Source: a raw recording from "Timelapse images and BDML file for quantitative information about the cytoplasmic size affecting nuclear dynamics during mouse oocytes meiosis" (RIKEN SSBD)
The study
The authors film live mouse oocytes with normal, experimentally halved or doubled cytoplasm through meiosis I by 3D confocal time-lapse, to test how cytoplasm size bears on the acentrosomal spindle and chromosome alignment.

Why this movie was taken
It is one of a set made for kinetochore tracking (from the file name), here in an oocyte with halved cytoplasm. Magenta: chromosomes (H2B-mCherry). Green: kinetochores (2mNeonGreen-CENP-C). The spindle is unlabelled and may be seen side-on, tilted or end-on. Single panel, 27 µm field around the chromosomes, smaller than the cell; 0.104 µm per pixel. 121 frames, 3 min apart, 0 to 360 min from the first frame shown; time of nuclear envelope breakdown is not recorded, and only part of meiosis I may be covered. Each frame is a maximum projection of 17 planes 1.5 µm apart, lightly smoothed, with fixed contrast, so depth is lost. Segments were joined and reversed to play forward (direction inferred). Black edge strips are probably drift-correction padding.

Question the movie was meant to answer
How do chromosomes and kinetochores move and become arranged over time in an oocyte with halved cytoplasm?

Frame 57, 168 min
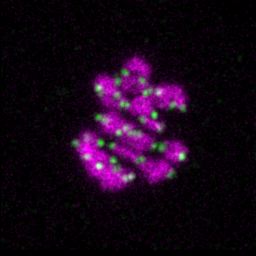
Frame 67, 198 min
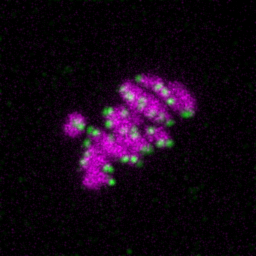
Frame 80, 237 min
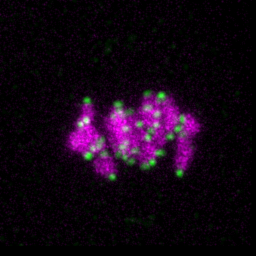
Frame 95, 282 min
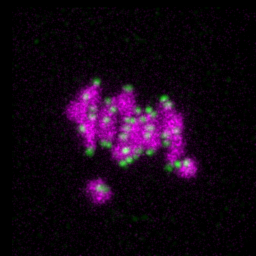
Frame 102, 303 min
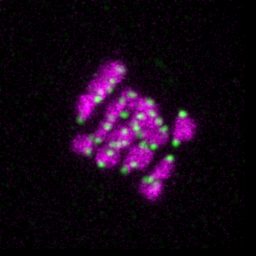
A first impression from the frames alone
Straying bivalents go outward with kinetochores trailing, against a simple pull toward a pole. Seen: at 198-204 min the bivalent moves out along the stretch axis with its close-set kinetochores on the side facing the plate, so chromatin leads. The later lower outlier also keeps its kinetochores on or toward the array side. Established: a chromosome pulled poleward by its kinetochores normally leads with them. This weakens the earlier reading of an unbalanced pull to one pole. Inference: the arms may be pushed outward (arm ejection, or slipping off the spindle surface) while kinetochores stay tethered, or the bivalent may already be at or behind a pole, with its kinetochores facing back to it. Both outliers reach about 10 µm from the array centre by eye, similar to the distance of the faint patches, which favours the second idea.

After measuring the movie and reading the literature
Straying chromosome travels outward with attachment points trailing
In one mouse egg cell with half its cytoplasm, one of two chromosome pairs that strayed from the central row moved clearly outward with its attachment points trailing on the inner side, then came back; the cause was not tested and lost depth could hide part of it.

The tests that would decide the mechanism (3D kinetochore tracks, tubulin, a pole marker, chromokinesin reduction) cannot be run on these projections. What follows separates what is seen from what is inferred.

Seen: late in this halved oocyte one bivalent leaves a formed plate at frame 67, is furthest out at frames 70-71 and rejoins by frame 75. A second makes a shorter trip at frames 93-99. Two faint green patches lie opposite each other along the plate normal. That they mark poles is inferred, and the search range partly sets their distance.

Against these patches the first bivalent goes from 4.6 to 10.7 µm along the axis, with the pole near 9.2 µm. Its kinetochores lie 111, 157 and 173 degrees from the next outward step, and 56-57 degrees from the large return step. The second keeps its kinetochores on the array side but moves nearly sideways to them (78-121 degrees on large outward steps) and stops at 8.2 µm, short of its pole. Clear trailing is therefore shown in 1 of 2 events.

The reader's preferred idea, a bivalent at or behind the pole with kinetochores facing back, fits only frames 70-72 of the first event, by a margin (0.8-1.5 µm) close to the likely error of the patch. Earlier, inside the half-spindle, its kinetochores already faced the equator (99-113 degrees from the near pole). Arm ejection is a poor alternative there, because it pushes away from the near pole.

Inward facing is common but not a rule. It holds in 58 of 58 scored chromosome-frames here, 7 of 8 far outward-moving ones in the control, and for two far outliers in the doubled oocyte. Against it: only 12 of 20 late control frames and 56% of 16 pooled doubled frames face inward, and other doubled blobs face outward. These are repeated views, not independent chromosomes.

The simplest inference is an unstretched, mono-oriented or laterally attached bivalent moving on the spindle surface with its kinetochores turned toward microtubules. What drives it outward is untested.

Could processing have produced it? Maximum projection could: the offset is only 0.4-0.8 µm, and at frames 67-68 most of it may lie in z, which would hide an ordinary kinetochore pull. Single frames were measured without time averaging, and the result survives reversal of time.

The source text was not available. The nearest paper opened, PMC9101661, already describes mono-oriented chromosomes facing the equator near mitotic poles. What is left as new is one measured track in mouse meiosis I.

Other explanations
1. Ordinary poleward kinetochore pull hidden by projection. For: the offset is only about 0.4 µm at frames 67-68, so most of it may lie in z. Against: the axial part points away from the near pole in 7 of 7 frames. About 0.25.
2. Arm ejection (chromokinesin push). For: chromatin leads outward. Against: established polar ejection acts away from the near pole (PMC9101661), but this bivalent moves toward it from inside the half-spindle (axial 4.6-6.9 µm). Could act only past the pole. About 0.1.
3. Bivalent behind the pole throughout (the reader's preferred idea). For: outlier 1 lies 0.8-1.5 µm beyond the patch at frames 70-72, facing 27-60 degrees from it. Against: false for its outward leg; outlier 2 never passes the patch. About 0.1.
4. Spindle rotation or drift. Against: positions are in the pole-to-pole frame and outward steps reach 2.5 µm in 3 min. About 0.05.

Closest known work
Nearest opened: PMC9101661 (passages read), a review of polar chromosomes in mitosis. Same: chromosomes near or behind poles, mono-oriented ones facing either the equator or the periphery, ejection opposing poleward pull. Differs: centrosomal somatic cells, not bivalents. Left as new: a single measured track of kinetochore facing against motion in mouse meiosis I.
PMC5832872 (passages read): HeLa chromosomes moving along the spindle surface with lateral attachment. Differs: mitosis, motion toward the equator.
PMC12457643 (passages read): mouse oocyte bivalents at the outer equator fail to stretch when KIF11 is reduced. Differs: equatorial position, no polar excursion in the passages read.
PMC12214816 (passages read): misaligned chromosomes (over 5 µm from the equator) after MPS1 inhibition in oocytes. Differs: kinetochore facing not described in the passages read.
PMC2615114 (opening seen in checks, not opened): moving achiasmate chromosomes in fly oocytes.
PMC5716262 (reduced-volume oocytes): tried, not in the open collection.

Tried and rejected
The first two scripts failed on a missing module and were rerun. The doubled scan returned nothing with a tight area limit and was redone wider (output cut at frame 95). The pooled doubled count in a check (56% inward of 16; far ones 53% of 15; 2 late ones both outward) goes against general inward facing; it rests mainly on early frames and is kept as contrary evidence. Pole patches were not visible in the doubled movie. The patches at frames 73 and 97 were replaced by interpolated positions. Could not be run: 3D tracks, tubulin or pole marker, Kid reduction.

